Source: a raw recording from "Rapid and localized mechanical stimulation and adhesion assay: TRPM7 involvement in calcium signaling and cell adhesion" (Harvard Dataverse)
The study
The authors vibrate a soft gel beside human umbilical vein endothelial cells (HUVECs) with a glass probe and record calcium. One series varies the gel coating (full fibronectin, low fibronectin, none); another compares TRPM7 siRNA with non-targeting siRNA.

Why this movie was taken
It is one of many recordings in the coating series, from the untreated condition: 20 kPa polyacrylamide without crosslinker or fibronectin, no siRNA, 37 C. Left: DIC. Right: same field, YPet/ECFP ratio of the Cameleon calcium sensor (higher = more calcium), log colour scale from blue (<=1.5) through cyan (2.0), green (2.7) and yellow (3.7) to red (>=5). Brightness follows sensor fluorescence; colour in dim areas is unreliable. Widefield, 40x; pixel size not recorded (about 0.4 µm, inferred). There are 15 unevenly spaced frames at 0, 30, 60, 90, 120, 211, 217, 227, 237, 247, 257, 267, 297, 327 and 357 s. The stimulus falls in the unfilmed gap between frames 5 and 6; vibration (about 207 Hz, about 6 µm from the cell edge per the paper) is not seen and probe position is not logged. Fluorescence was smoothed and background-subtracted, without bleach or drift correction.

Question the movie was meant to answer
Does the calcium ratio of a cell on an untreated gel differ before and after the stimulus, and if so where and for how long?

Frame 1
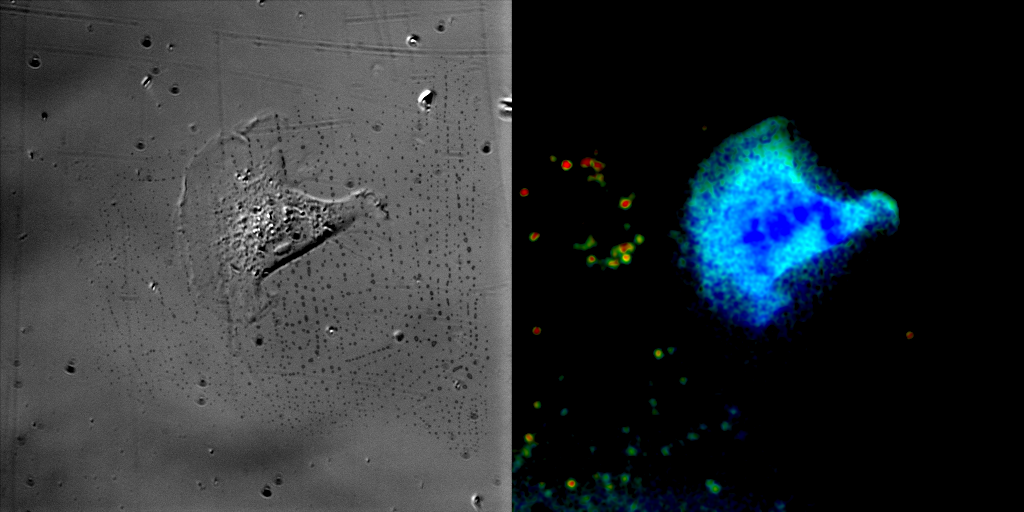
This is a single human umbilical vein endothelial cell, a type that in the vessel senses flow and stretch. At rest, pumps keep its cytosolic calcium low by pushing it into the ER and out of the cell. In endothelium generally, mechanical force can open calcium-permeable channels, with TRPM7 a candidate in this study, and ER release may amplify the entry. Calcium binding folds Cameleon, bringing ECFP and YPet closer and raising the ratio. The coming vibration should reach the cell through its adhesions to the gel. Here the gel has neither crosslinker nor fibronectin, so integrins probably have little bound ligand unless serum or the cell supplies matrix.

The cell is nevertheless well spread and polarised, with a broad, thin lamella on one side and a narrow process opposite, while vesicles and organelles crowd its thick centre. Its calcium looks resting: the ratio is about 1.5–2 through most of the body, with no discrete hot spot. Central patches read lowest, perhaps because organelles exclude the sensor or add ECFP-channel autofluorescence. The tip of the process and the thin margins read somewhat higher, but their dim sensor signal makes a true calcium gradient uncertain. The following pre-stimulus frames will show whether this baseline holds.

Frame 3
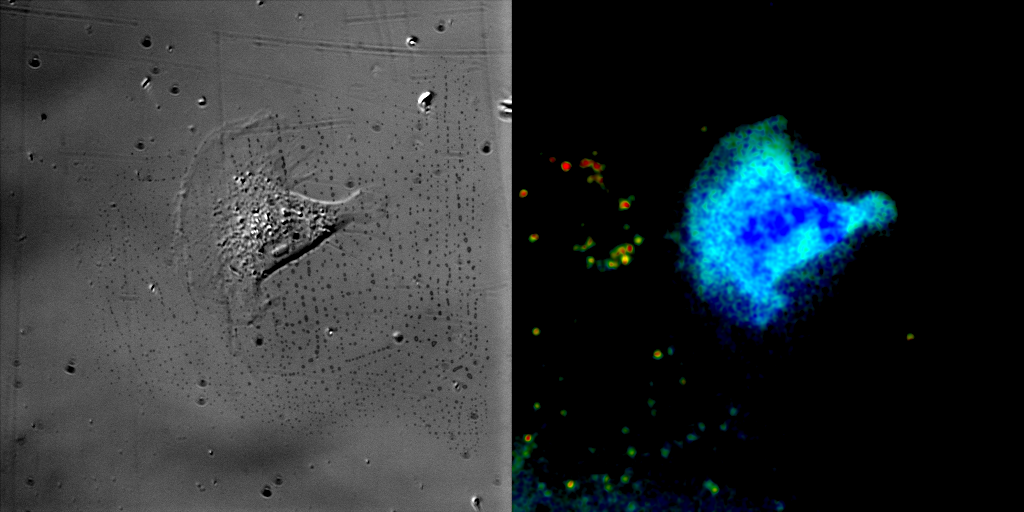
The cell holds calcium near its resting level across the first three pre-stimulus frames (about 60 s on the recording schedule). Entry and leak are evidently balanced by the pumps, with no wave or lasting hot spot, though brief transients between frames would be missed. The body stays near 1.5–2 with a steady average of about 1.8, and the central patches remain lowest. The band beside the long straight edge reads about 1.9 in every frame, a steady regional offset rather than a calcium rise.

The process tip still reads slightly high, near 2.0, but its sensor signal is dim. The process itself is starting to withdraw: the folded fringe at its tip flattens in DIC and its sensor-bright area shrinks by about a tenth, while the broad lamella keeps its extent. Nearby debris stays equally sharp, so this is probably real remodelling, as if the process were the cell's rear, rather than a focus shift. The lamella's upper margin also loses its sharpest fold, so some actin-driven ruffling may have subsided. Fine strands now show along the concave flank, probably retraction fibres, which would suggest some adhesion despite the absence of added fibronectin.

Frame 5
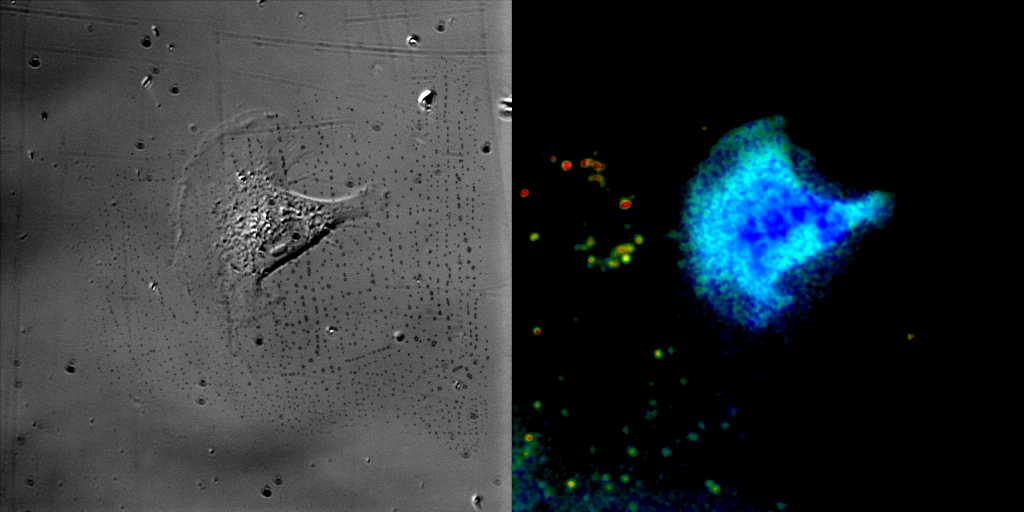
The cell reaches the last frame before the vibration (120 s on the recording schedule) with its calcium still at rest, so entry, leak and pumping remain in balance. The ratio stays near 1.5–2 across the body, lowest in the central patches, and no wave or local rise spreads from the lamella or process. The slightly higher band beside the long straight edge persists from frame to frame, a stable regional difference in sensor ratio, though not necessarily in calcium.

The process keeps withdrawing: its rounded end narrows, and its sensor-bright area is now about a third smaller than at the start, leaving a ragged, folded fringe in DIC. The tip's ratio eases to about 1.8–2.0, close to the body, as it dims. The cell also loses sensor signal along the concave flank, while the lamella's signal holds or rises slightly. This looks like slow withdrawal of a cell rear at resting calcium, probably by actomyosin, with the lamella as the front. Surrounding debris stays equally sharp, so a focus shift is unlikely. These five frames give the baseline for judging any response after the stimulus, including a process that was already shrinking.

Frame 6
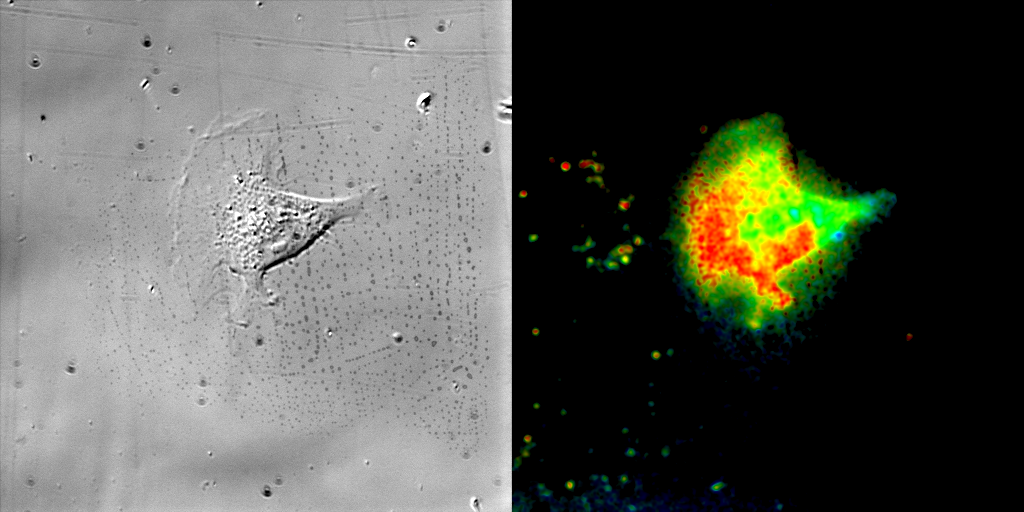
The cell's cytosolic calcium has risen strongly by the first frame after the stimulus (211 s on the recording schedule). Cameleon's ratio doubles, from an average of about 1.8 to 3.7, and reads about 3–4.5 through most of the body, while the background debris keeps its ratios, arguing against a channel-wide imaging shift. Calcium input now probably exceeds, or recently exceeded, pumping. In HUVECs vibrated the same way on fibronectin-coated gels, the cell-wide response needed calcium entry through stretch-activated channels and then phospholipase C and ER release (PMC3203865). The same chain would fit here, perhaps with TRPM7 as the channel, but neither source is resolved.

The rise is uneven: strongest in the lower, lamella-side body, along the long straight edge and at the lower corner, about 3 in the central patches and upper lamella, and only 2–2.5 at the process tip. The unfilmed 91 s hides its onset, so this need not mark where calcium entered.

At the lower corner the thin margin has pulled in, leaving curved folds and two small protrusions where it had reached. The gel movement or probe may have deformed it directly: other untreated cells show a dented margin on this same side after the stimulus, even with almost no cell-wide calcium rise. Calcium-driven myosin could add to it. Surrounding debris shows no obvious defocus. Sparse ligand evidently did not prevent a response, if the vibration caused it.

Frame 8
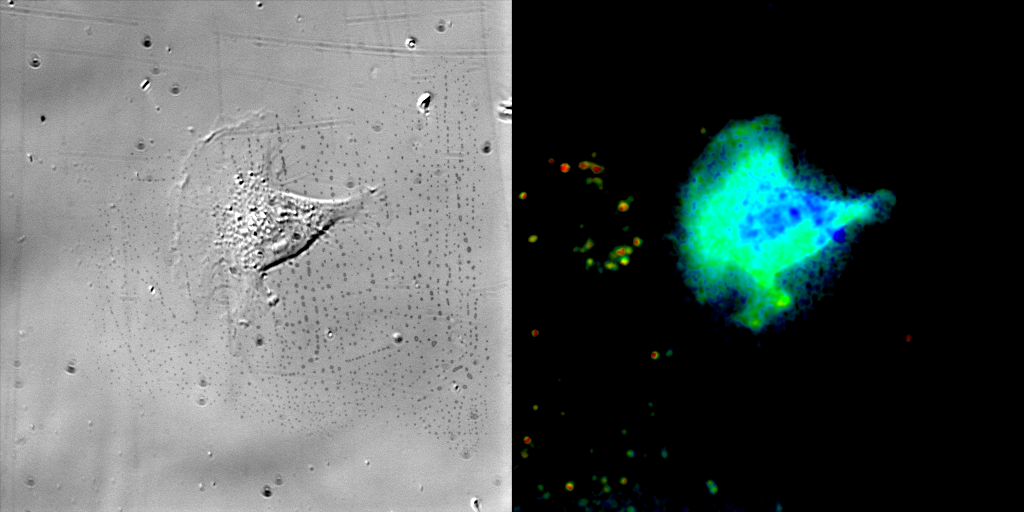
The endothelial cell completes its calcium spike and clears most of it by 227 s on the recording schedule. From 211 to 217 s the upper lamella climbs from about 3.1 to 4.5 and the process tip from about 2.4 to 4.4, while the lower body has already levelled off or begun to fall. The earlier unevenness was therefore largely a wave still spreading away from the lower lamella-side body, and the rise probably began shortly before 211 s. Almost the whole cell has now at least doubled its ratio. Travel this far in 6 s suggests regenerative ER release through IP3 receptors, in line with the loss of cell-wide responses when phospholipase C or ER stores were blocked (PMC3203865). Diffusion could help, and the source is unresolved here.

Within the next 10 s, the average ratio falls to about 2.1, removing some 85% of the rise. SERCA and plasma-membrane pumps probably now outpace release and entry. The lower corner stays highest, near 2.4–2.6, suggesting slower clearance or lingering entry. Central patches remain lowest throughout, supporting a sensor or organelle effect.

The lower margin does not relax with the calcium: the corner's protrusion becomes more compact, and the neighbouring lower lamella loses about a fifth of its sensor signal while the upper rim stays brighter than before the stimulus. The lower side is probably thinning or withdrawing.

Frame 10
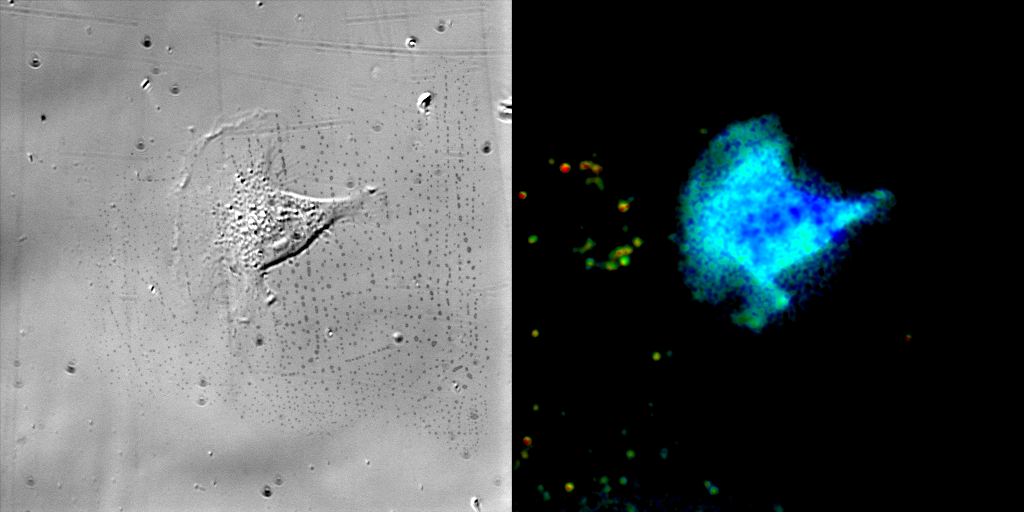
The endothelial cell keeps clearing its calcium and approaches rest by 247 s on the recording schedule, so a lasting raised plateau looks unlikely. By 237 s the ratio is about 1.9–2 across most of the body, then falls only slightly further. This slowing tail is what pumps would give as cytosolic calcium falls and they have less to move. SERCA and plasma-membrane pumps probably share the work, the former refilling the ER. Several background particles also lose ratio in the last step, so part of that small decline may be imaging.

The lower corner falls too, to just over 2, which favours slower clearance there over lingering entry. The central patches decline yet stay lowest, consistent with a local offset on top of a shared calcium change.

The cell does not simply return to its old shape. The lower lamella keeps thinning or withdrawing: its sensor-bright area falls by roughly another 40% over these 20 s, while the upper rim holds steady, so bleaching alone does not explain it. The corner's small protrusion remains. The change outlasts most of the spike, as continued contraction or a margin pulled loose from sparse adhesions would predict.

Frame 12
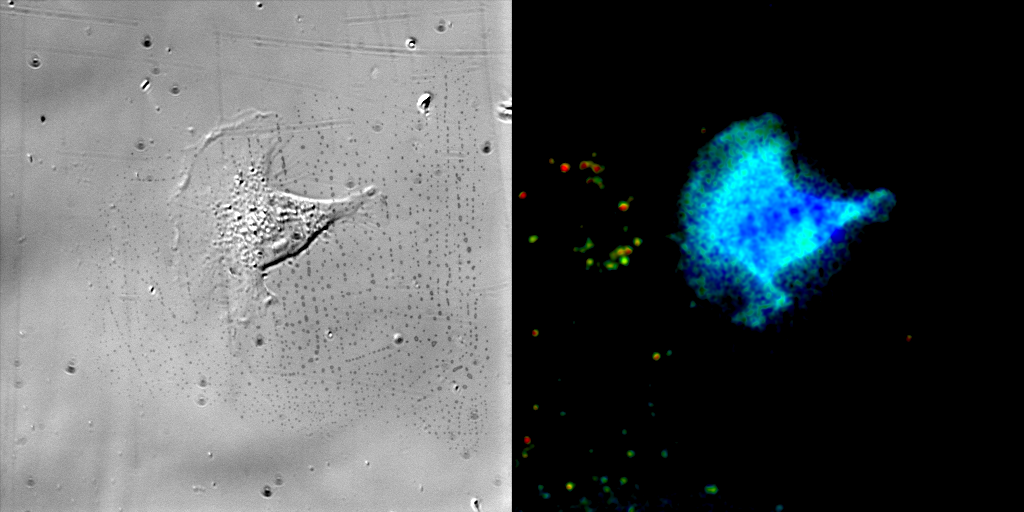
The endothelial cell has essentially returned to its resting calcium balance by 267 s on the recording schedule, roughly a minute after the spike was first recorded. The average ratio is about 1.85 at 257 s and 1.87 at 267 s, against 1.83 before the stimulus. Several background particles also read higher at the end, so this tiny rebound is no evidence of renewed release or entry. No second wave appears, which suggests that entry and leak are again matched by pumping.

The lower corner, last to clear, now falls to about 1.9–2, supporting slower removal there rather than sustained entry. The band beside the straight edge stays slightly high. The central patches stay lowest but settle about 0.1 above their pre-stimulus value, too small in a region of uncertain sensor signal to call lasting calcium elevation.

The corner protrusion draws out into a smoother web, and the process tip looks less folded. The lower lamella's withdrawal slows but is not undone: its sensor-bright area stays at well under half of the pre-stimulus value. Shape therefore has not followed calcium back to rest. Debris sharpness is steady, so refocusing is an unlikely cause.

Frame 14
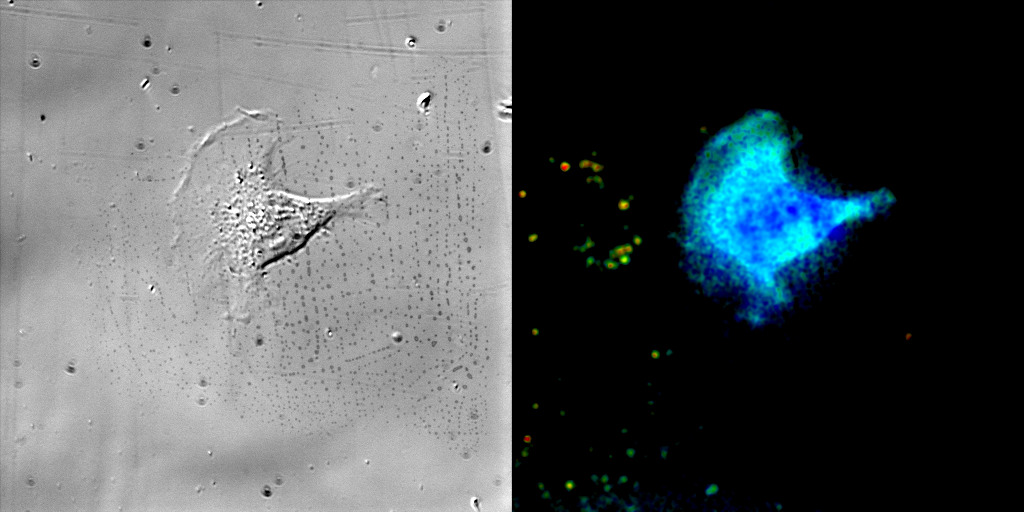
The endothelial cell holds its calcium near rest through 327 s on the recording schedule, with no second spike in the sampled frames, so pumping again matches entry and leak. The body stays near 1.7–2, with the straight-edge band slightly higher and the central patches lowest. The lower corner reads a little lower, near its pre-stimulus value, but its sensor signal is dim, so this is only weak evidence of further calcium clearance.

The cell's shape keeps changing, in opposite directions on its two sides. The corner's small protrusion shrinks by 297 s and is essentially gone by 327 s, while sensor signal there and in the neighbouring lower lamella falls further. The margin therefore flattens or is drawn in rather than spreading back out, so relaxation of a contracted margin is only part of the story at best. Meanwhile, folds along the upper lamella sharpen and rise to a peak, its rim gains about a fifth in sensor signal, and the process tip regains a ragged fringe. Renewed actin-driven ruffling on the upper side with withdrawal below would fit a cell turning its activity away from the lower margin. Because one side gains as the other loses, neither bleaching nor a uniform focus shift explains it.

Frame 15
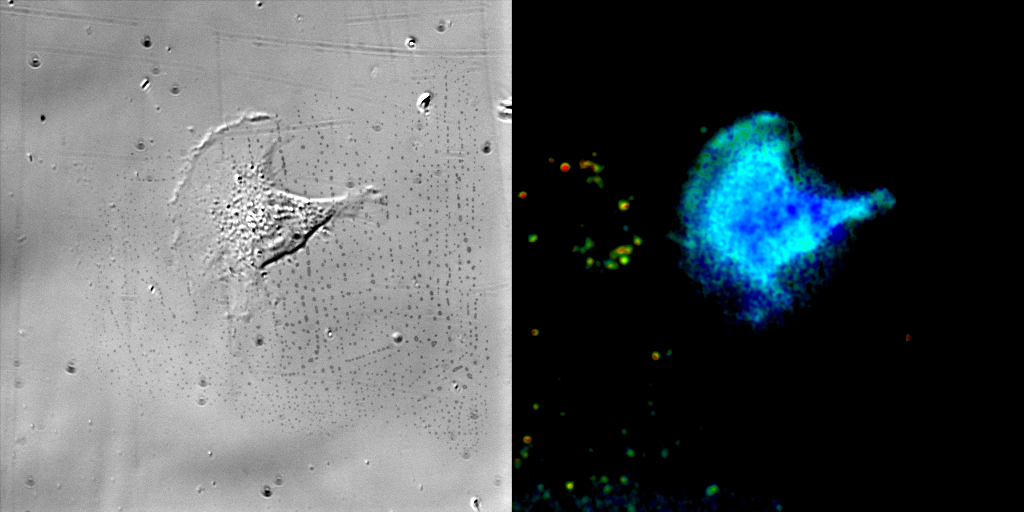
The endothelial cell ends the recording with calcium near its pre-stimulus level and no second spike in the sampled frames. Its body stays near 1.7–2, averaging 1.85, with the straight-edge band still slightly high and the central patches low. Pumps are again probably matching entry and leak. The thin upper lamella reads near 2.0, a little above the body, as it did before the stimulus, but its sensor signal is dim, so this is not good evidence for local entry.

The lamella's margin keeps remodelling: the peaked fold at its top flattens into a short bar, and the rim beside it forms a thicker, beaded ridge that holds more sensor than at any time before the stimulus. Actin turnover could fold and merge ruffles like this at resting calcium. The lower lamella stays thinned and shows no re-spreading.

Calcium therefore rose across the cell and largely cleared within tens of seconds of being first recorded, despite the untreated gel, but the shift in shape from the lower side to the upper rim outlasted it by at least two minutes. With onset unfilmed and no unstimulated control here, vibration remains the probable, not proven, trigger, and the channel is unidentified.

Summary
The endothelial cell keeps cytosolic calcium low by balancing entry and leak against pumping into the ER and out of the cell. All times follow the recording schedule. From 0 to 120 s Cameleon averages about 1.8 in the body, with no wave, while the narrow process slowly withdraws. By 211 s, the first frame after the gap, the average has doubled to 3.7, highest in the lower, lamella-side body, with the process tip still near 2.4. By 217 s the tip and upper lamella reach about 4.5 while the lower body levels off. Such fast spread suggests regenerative ER release triggered by mechanically gated entry, the chain found in HUVECs vibrated this way on coated gels (PMC3203865); neither source is resolved here.

Removal then dominates, probably through SERCA and plasma-membrane pumps. About 85% of the rise is gone by 227 s; the body averages 1.9 by 237 s and is near rest by 247–267 s, then stays there to 357 s. The lower corner, pulled in and folded at 211 s, clears last. Shape does not follow calcium back: the lower lamella loses more than half its sensor-bright area, while the upper rim ruffles and gains signal to the end.

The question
Yes, the ratio differs, but only transiently. It is 1.5–2 in the five pre-stimulus frames (0–120 s), and strongly raised at 211 and 217 s across the cell, reaching the upper lamella and process tip last. It is modestly raised at 227 s, only slightly by 237–247 s and longest in the lower corner, and near baseline from 257 s through 357 s. The strong phase was recorded for 6–16 s and the whole elevation for roughly 30–45 s; its full duration is unknown because onset was unfilmed.

The movie answers the before/after difference and its decay clearly, but where it began only partly. It cannot prove that vibration caused the rise. The filming gap alone does not produce one: of three other untreated cells, two kept a flat whole-cell ratio and one responded mainly at its lower margin. Of two fibronectin-coated cells, one rose cell-wide and one did not. So few cells cannot show what the coating contributes.

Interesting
The lower corner deforms and clears calcium slowest. Other untreated cells show a dented or locally raised margin on this same side, so the probe probably stood there, and dents appear even without a cell-wide spike. Direct deformation is thus as likely as calcium-driven contraction. Confidence is moderate for the side, low for the cause. Log the probe position and image myosin light chain with calcium, with and without blebbistatin.

The upper lamella and process tip rise after the body. They lie farthest from the lower side, so a wave leaving that side is the simplest reading. Confidence is moderate, resting on two frames and dim signal at the tip. Film continuously through stimulation, then block IP3 receptors or remove external calcium.

After the spike the cell thins below and ruffles above for at least two minutes. It may be turning away from the disturbed margin. Confidence is high for the opposite changes, since bleaching or refocusing would not produce both, and low for a link to calcium, as the process was already withdrawing. Follow unstimulated cells and track the edges for longer, with an actin marker.

